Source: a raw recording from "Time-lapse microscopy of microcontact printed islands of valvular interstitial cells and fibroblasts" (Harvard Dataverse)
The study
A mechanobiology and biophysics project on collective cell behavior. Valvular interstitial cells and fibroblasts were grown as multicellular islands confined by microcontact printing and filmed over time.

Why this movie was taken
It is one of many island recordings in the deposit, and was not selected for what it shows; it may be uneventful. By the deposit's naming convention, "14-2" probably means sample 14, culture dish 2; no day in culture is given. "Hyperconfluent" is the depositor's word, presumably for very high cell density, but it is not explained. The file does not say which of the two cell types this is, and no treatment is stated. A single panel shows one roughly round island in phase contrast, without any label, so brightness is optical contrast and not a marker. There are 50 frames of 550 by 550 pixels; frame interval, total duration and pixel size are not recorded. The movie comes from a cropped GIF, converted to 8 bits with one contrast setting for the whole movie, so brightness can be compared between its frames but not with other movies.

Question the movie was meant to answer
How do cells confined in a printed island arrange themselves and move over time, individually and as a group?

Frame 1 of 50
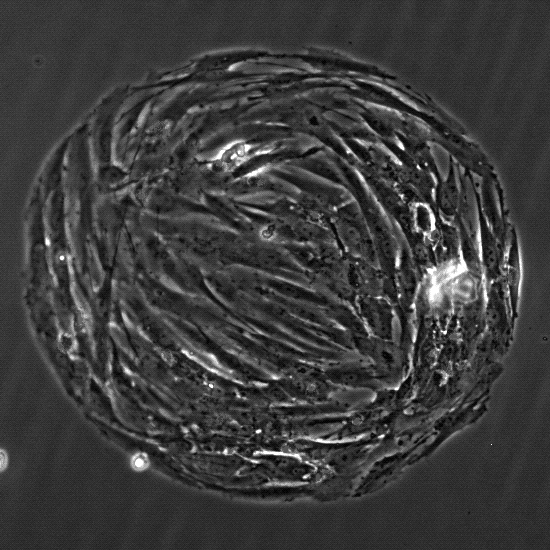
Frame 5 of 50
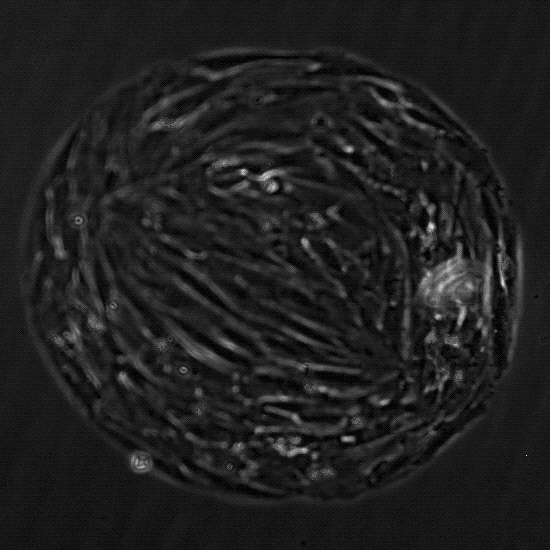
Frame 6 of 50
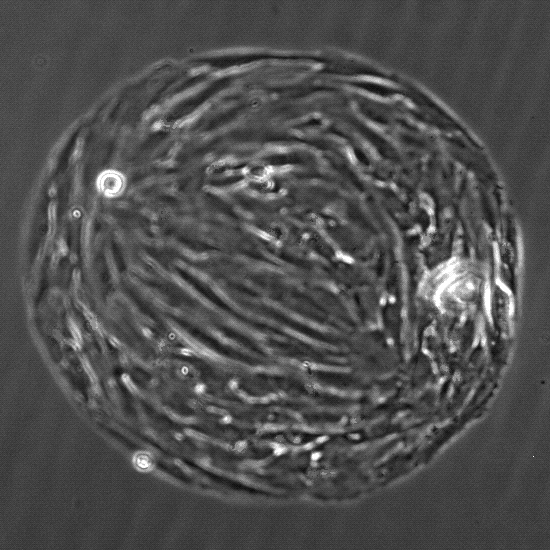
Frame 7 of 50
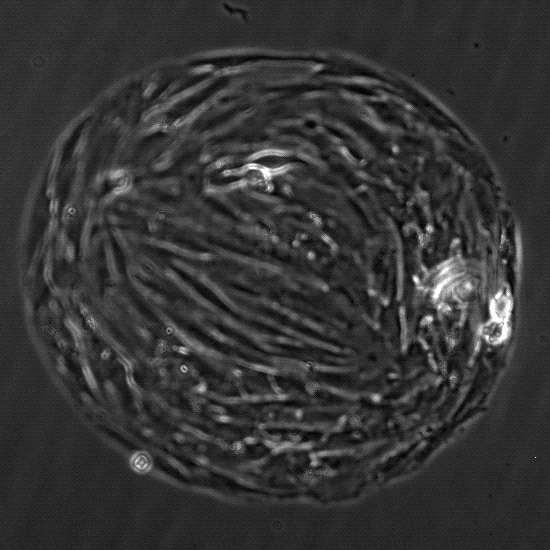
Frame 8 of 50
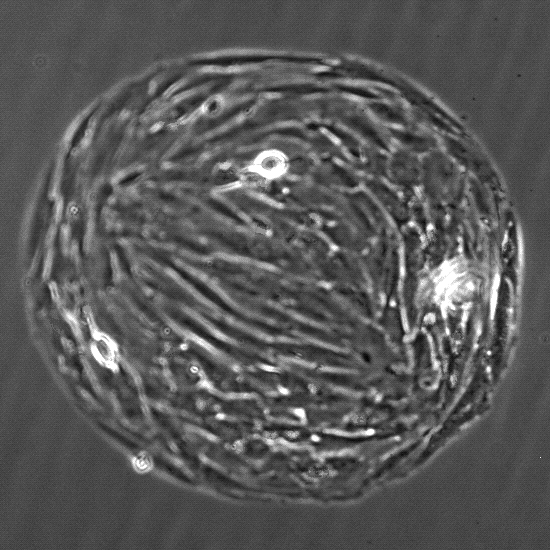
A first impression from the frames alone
Rim layers creep inward while the outer border stays fixed. The notes measure inward motion of about a sixth of the radius beneath an unchanged border. Material must therefore be replaced at the edge and removed, compressed or stacked farther in. Rim divisions, spreading or outward crawling beneath the visible cells could supply the edge. Circulation in depth is a guess, because phase contrast shows one projected layer.

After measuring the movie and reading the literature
Rim cells drift inward under a fixed edge
In a dense round island of spindle cells the visible outlines near the rim drift on average toward the middle while the outer border stays put, so the edge is probably being refilled, though by what route cannot be seen.

Two tests that the interpretation needs cannot be run here: depth imaging and tracking of labelled nuclei. What refills the edge is therefore not shown.

Spindle cells on this printed disc lie mostly along its border. The first reader said these layers creep inward while the border stays fixed. The direction is right. The border's mean radius stays within about 246-249 px, with local retreats and refills. Of forward-and-backward-checked patches in the rim, 138 of 220 moved inward and 20 outward in the sharp half; in the blurred first half 144 of 283 moved inward and 68 outward. Dense velocimetry, which recovered a synthetic contraction, is inward in every sector and reverses with time.

The size was overstated. Patch tracks add up to about 22 px over the movie and velocimetry tracers to about 33 px: 9-14% of the radius, not a sixth. Two measurements weaken the early half: a correlation weighted to long-lived features shows hardly any drift there, and 17 very strict early tracks show none on average.

Drift, focus or magnification would move the border and a fixed bright mass; neither shows a net shift to match. A rotating spiral is unlikely, since tangential motion differs in sign among sectors. Both other islands drift inward, but island_3 in its second half only weakly by tracking, 37 of 79 inward and 22 outward. Because the images are projections, upper cells or surfaces sliding over still ones would look the same.

If outlines stand for cells, mass balance makes the outer 25-40 px a source and the interior a sink. Between about 30,000 and 47,000 px2 passes inward, about one ring's worth or more. Roughly seven rounding events within 30 px of the border (by eye, cell size assumed) look too few to supply it. Texture spacing shrinks 3-9%, less than the flow implies, so packing alone does not close the balance. No outward-moving population appears in the rim; a synthetic coherent one at 30% contrast would have been noticed, but a dim basal one would not.

I favour edge refilling by spreading or crawling, with overlap inside, at about 45%. The source paper could not be read; its record does not mention radial flow. Nearest is PMC11285874, with inward bulk flow in aggregates pinned at a micropattern edge. What remains new is the same kind of drift in flat, border-aligned spindle-cell islands, supported in three islands of unknown scale and cell type.

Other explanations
1) Recirculation in depth, outward below and inward above (15%). For: mass balance; seen in S180 aggregates (PMC11285874). Against: the rim correlation shows one inward peak [32], and a synthetic coherent outward layer at 30% contrast moved that peak outward, so such a layer would have been seen [39]. Not excluded: a dimmer, faster-decorrelating or unseen basal layer. Outward patches do exist (20/220 late, 68/283 early [40]). 2) Rim divisions alone (10%). Against: by eye about 7 rounding events within ~30 px of the border in 50 frames [26]; at an assumed 700 px2 per cell, about 5,000 px2 against 30,000-47,000. The count is rough and some rounded cells may be dying. 3) Motion of cell surfaces, debris or overlapping halos rather than whole cells (20%). For: some clear markers are surface particles [19]; nuclei are unlabelled. Not testable here. 4) Artefact: drift, focus, magnification, rotating-spiral effect or matching bias (10%). Against: fixed mass and border, time reversal, mixed tangential signs [9], three islands. For: methods disagree on rate by up to about two-fold in the main movie and more in island_3 late. Projection could mimic inward flow if upper cells slide over still ones.

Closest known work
PMC11285874 (opened in passages, 23, 28), nearest: S180 aggregates pinned at a micropattern edge; cells protrude, retract at the border, move up and inward while basal cells move outward. Same: printed edge, pinned border, inward motion by image velocimetry of transmitted light. Different: thick tumour-cell aggregates on soft gel with a basal actin channel. Left as new: a similar inward drift in flat spindle-cell islands with cells lying along the border; the basal outward part is not shown here. PMC10019763 (opened in passages, 35): dense C2C12 sheets stack, with sideways migration and daughters that cannot fit in the layer; unconfined, at +1/2 defects, no all-round influx. PMC8478414 (abstract only, 16): confined fibroblasts compact and align radially at the border. PMC10372565 (abstract only, 34): fibroblasts near imposed defects; density variation not explained by collective migration.

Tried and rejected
Automatic outline failed in blurred frames [5]; radial edge search used [8]. First three-movie velocimetry gave no output [10], rerun as 12-14. First tracer run gave NaN [31], fixed in 36. Template tracking of the fixed mass failed (correlation 0.17-0.30) [31]; centroid used [36]. Automatic division detection gave 564 mostly false candidates [22]; top 66 per half read by eye [26]. 8-step strict tracking kept too few tracks (17, 1, 1, 2, 0) [38]; 4-step tracking used [40]. The two-layer test was validated only for a coherent synthetic layer [39]. Missing tests: labelled nuclei, depth imaging, physical time and pixel scale, cell-by-cell division and death counts, and a no-flow control island.

